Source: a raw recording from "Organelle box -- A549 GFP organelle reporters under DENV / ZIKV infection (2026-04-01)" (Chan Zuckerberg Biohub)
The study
Live human A549 lung adenocarcinoma cells, each well carrying one GFP-tagged organelle marker (SEC61B, TOMM20, EEA1 or CLTA), were imaged in 3D every 6 h on a spinning-disk confocal. Wells were uninfected or infected with Dengue or Zika virus, two replicate wells each.

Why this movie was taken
It is one of 18 uninfected control fields with this marker (wells A1, A2), for comparison with infected wells; this field is from well A2. It was not chosen for what it shows and may be uneventful. Left panel: GFP-SEC61B, marking endoplasmic reticulum, as a maximum projection that may not span the cells' whole depth, shown with gamma 0.7 and fixed contrast; the brightest parts can saturate. Right panel: one plane of label-free phase, same field. Four frames, at 0, 6, 12 and 18 h after the first frame; 0.352 µm per pixel. In infected wells filming began a few hours after virus was added; this well received none. Cells can move, divide or detach unseen between frames. Bleaching, drift and focus are uncorrected. There is no nuclear or infection channel. Fields of one well may overlap and are not independent replicates.

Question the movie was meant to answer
Without virus, do the ER signal, cell shape and number of cells in the field change over 18 h, and if so how?

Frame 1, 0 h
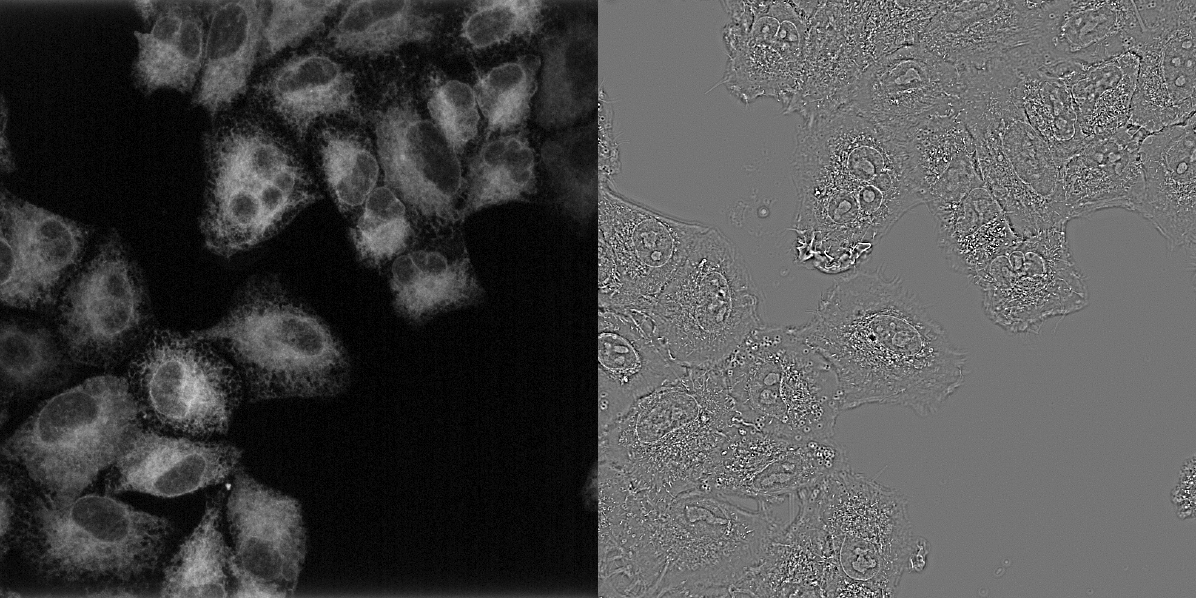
These A549 cells are flat, migratory lung epithelial cells, and their endoplasmic reticulum (ER) is one continuous membrane system in which secretory and membrane proteins are made. SEC61B is a tail-anchored subunit of the Sec61 translocon, the channel that passes new proteins into or across that membrane, so the GFP tag traces the nuclear envelope, the dense perinuclear ER and the peripheral tubules. Dengue and Zika viruses are known to rebuild ER membrane into replication sites (PMC8041242); this virus-free well shows how much the ER, cell shape and cell number vary through growth and movement alone.

At the start the cells look healthy and subconfluent, about 30 in two loose islands beside open substrate. Cells at the free margins spread thin, ruffled lamellae, and the ER thins from a bright mass beside the nucleus to a lacy network that stops short of the outermost edge in phase. SEC61B brightness differs between neighbours, probably reflecting unequal expression and cell thickness. Several cells, including one at the open margin, already have deeply lobed nuclei outlined by a SEC61B-marked envelope. One cell holds four rounded, ER-excluded compartments of unequal size; phase shows a rim and a nucleolus-like body in three of them, so it is very probably multinucleate, perhaps after a faulty division, while the smallest could be a micronucleus or vacuole. No cell is clearly in mitosis.

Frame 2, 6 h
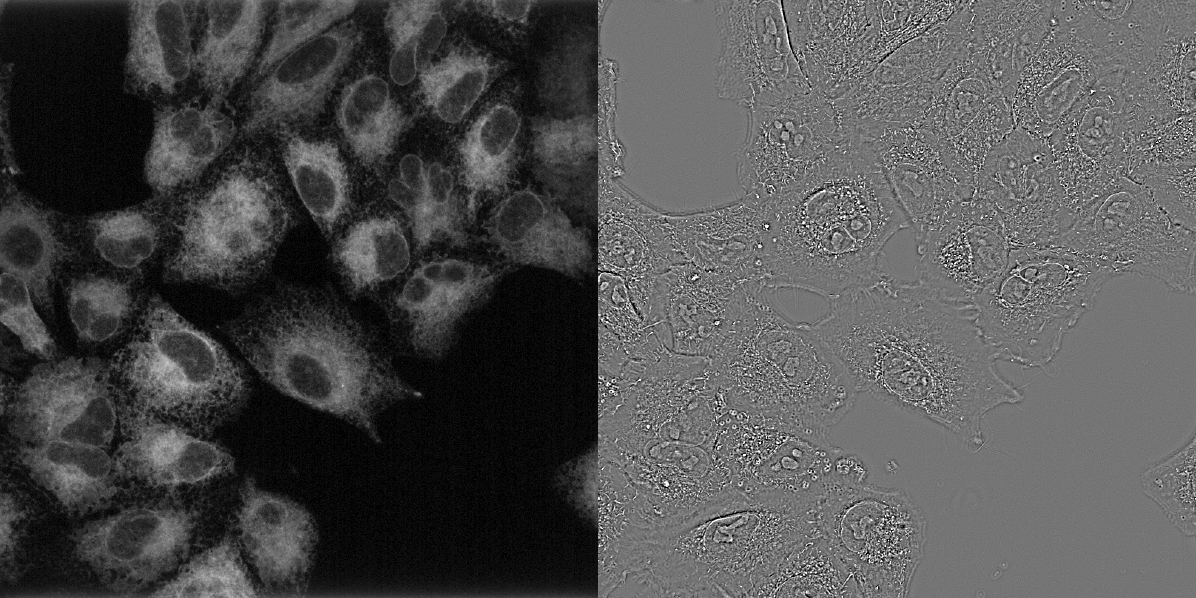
The two islands have joined into one loose sheet, because migrating and spreading cells have closed most of the channel between them; phase shows only small gaps left where their lamellae meet, and cells now cover about 77% of the field, up from 68%. The large cell at the lower margin has spread and pulled into a polarised shape with a pointed end over open substrate. Its ER has extended with it as a wide lacy network, as expected if tubules are drawn outward along microtubules, by motors and by attachment to growing tips (PMC7090928).

The field holds somewhat more cells, about 35. Two small neighbours with compact nuclei at the former left island's upper edge could be daughters of one division, but six hours unseen leaves immigration equally possible. Lobed nuclei with a continuous SEC61B-marked envelope persist in several cells, including the marginal cell that had one at the start, so this shape is a standing feature of these cells without virus.

The probable multinucleate cell keeps its rounded, rimmed compartments in phase, though ER now obscures them in projection, perhaps because ER overlies them. SEC61B stays reticular, with no clear overall brightening or large new aggregates.

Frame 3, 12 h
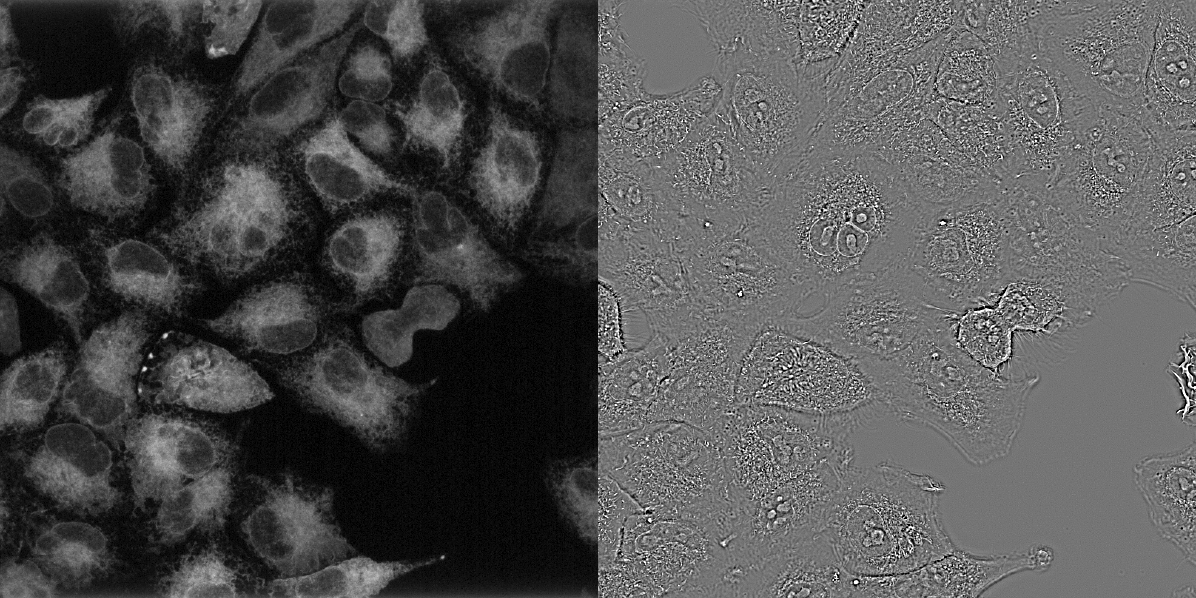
The virus-free population is dividing as well as spreading, and cells now cover about 87% of the field. At the open margin a cell is in cytokinesis: phase shows two refractile lobes joined at a narrow waist, with retraction fibres still anchored to the substrate. Its SEC61B signal is smooth, without a clear nuclear outline, probably because the rounded cell is thick and its mitotic ER is reorganised. By position it may be the marginal cell that had a lobed nucleus at 6 h. In the upper sheet, where one cell lay at 6 h, two small matched cells meet at a sharp border with nuclei abutting and ER on the far sides, probably recent daughters. A compact cell cut by the field edge also has smooth SEC61B, no nuclear outline and retraction fibres, so it is probably mitotic too.

A contracted cell in the lower sheet has coarse, swirled ER, no nucleus in either channel, and bright SEC61B spots along one edge; another at the upper border also lacks a clear nucleus and carries an edge patch. Early mitosis fits best: the nuclear envelope is absorbed into the ER at mitotic onset (PMC11239909), and cell margins retract as adhesions disassemble (PMC9106588). Stress or early death remains possible, infection does not.

The probable multinucleate cell shows three abutting, rimmed nuclei in phase, two of them clear in SEC61B. Most other cells keep reticular ER, without general brightening.

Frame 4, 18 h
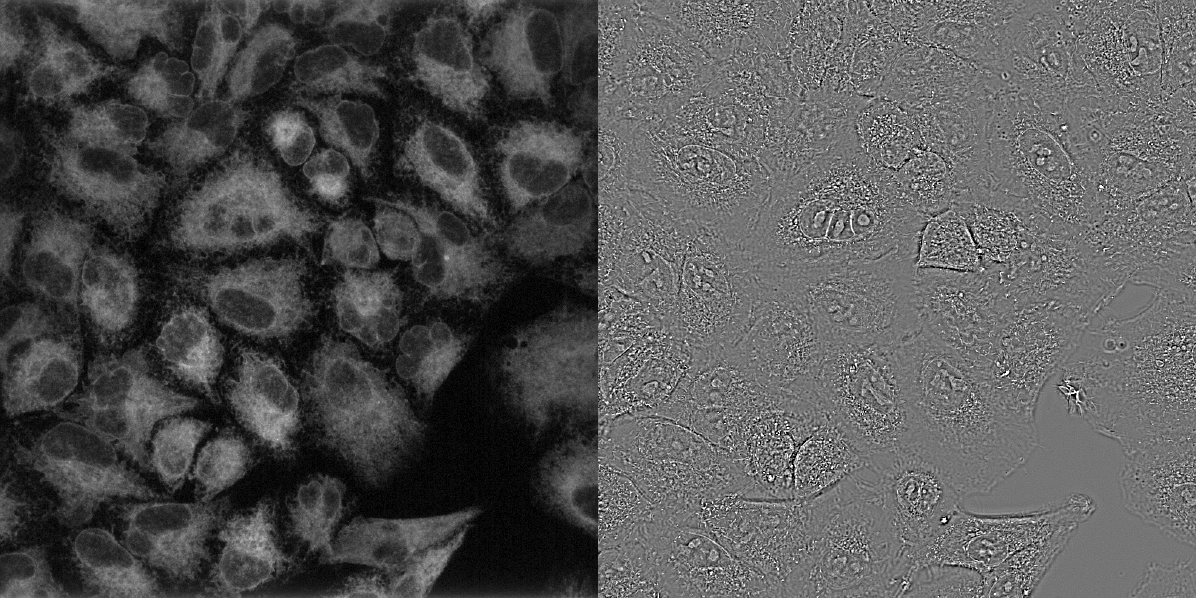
The virus-free population keeps proliferating and closing its open substrate, covering about 97% of the field. Three pairs of compact cells have matched size and SEC61B brightness, and phase shows sharp borders within them, as expected of young daughters still respreading, although their divisions went unseen. The uppermost pair is rounder and brighter than the pair seen nearby at 12 h, so it may come from a newer division. The cell in cytokinesis is gone from the margin; two spread cells with lobed nuclei near its site may be its daughters, with nuclear envelope and reticular ER rebuilt.

Two interphase-looking cells of similar SEC61B brightness now occupy the contracted cell's site, and its bright edge spots are absent. The edge patch on the second contracted cell is gone too. Division is therefore more likely than death, though recovery plus immigration remains possible.

The probable multinucleate cell survives with three ER-rimmed nuclei side by side, each with a nucleolus-like body in phase. Cells at the right have spread into the gap as thin lamellae with diffuse, lacy ER, meeting the sheet.

Over 18 h, cell number rises from about 30 to about 50 and shapes cycle between spread and compact, while the ER stays mostly reticular without general brightening. Lobed nuclei and transient ER-bright cells thus need no virus.

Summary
These A549 cells carry one continuous ER, marked by SEC61B of the protein-translocating channel, running from the nuclear envelope through dense perinuclear ER to peripheral tubules. It must reshape whenever a cell spreads, moves or divides. At 0 h two loose islands lay beside open substrate. By 6 h spreading and migration had joined them, and peripheral ER had extended into the widened cells, probably along microtubules. At 12 h a marginal cell was in cytokinesis with smooth SEC61B and no clear nuclear outline, two small matched cells stood where one had been, and two contracted cells lacked a clear nucleus, one with coarse, swirled ER; these were probably in early mitosis. By 18 h interphase-looking cells with reticular ER occupied the sites of the cytokinesis and the swirled-ER cell, so ER and envelope had probably been rebuilt after division, although no daughter was followed continuously. Three compact, matched pairs at 18 h are probably recent daughters. A cell with three nuclei in phase persisted throughout. The sheet closed most of its open substrate by growth and movement, with no virus present.

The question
This movie answers partly. Cell number clearly rises, by eye from about 30 at 0 h to about 35, about 44 and about 50 at 18 h, counting cut-off cells (uncertain by a few), and cell cover rises from about 68% to 97% of the field. The cytokinesis at 12 h and the pairs at 12 and 18 h show that division contributes, but immigration cannot be separated from it at 6 h intervals. Shape changes in individual cells: spread at 6 h, rounded or contracted at 12 h, compact pairs at 18 h. ER stays reticular in most cells in all four frames. Mean SEC61B signal at 18 h is within about 8% of its 0 h level, up or down depending on how the cell area is defined, so there is no general brightening; bleaching, focus and projection depth are uncontrolled. In two other uninfected fields the mean over the phase-covered area, which rises about 6% here, rose about 19% and 25%, perhaps with crowding and thicker cells, so uninfected fields vary. One field cannot define the uninfected range or show an infection effect.

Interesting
1. Lobed nuclei are present in several cells from 0 h. By position, one marginal lobed cell may be the cell dividing at 12 h, and the two cells near that site at 18 h are lobed again. Lobing may therefore be a lasting trait that is re-formed after division, rather than a brief stage of mitotic exit. Confidence is low, because the lineage is inferred from position. Test: image DNA and lamin every 5–10 minutes and score lobing in mothers, and in daughters against time since division.

2. The multinucleate cell shows no division over 18 h, and its nuclei regroup from a cluster to a side-by-side row. It may be arrested after failed cytokinesis, but 18 h is short, and one study found that cytokinesis failure by itself does not arrest mammalian cells (PMC554097). Multinucleation is fairly secure, arrest is a guess. Test: DNA stain, a FUCCI cell-cycle reporter, and p53/p21 staining.

3. SEC61B spots mark the pointed tips of marginal cells at 6 and 12 h, and one edge of each of two contracted cells at 12 h. ER may be trapped and compacted where adhesions hold a retracting edge, including during mitotic retraction. Confidence is moderate for the spots, low for the cause; tag aggregates are possible. Test: fast imaging with a luminal ER marker, a plasma-membrane dye and paxillin.

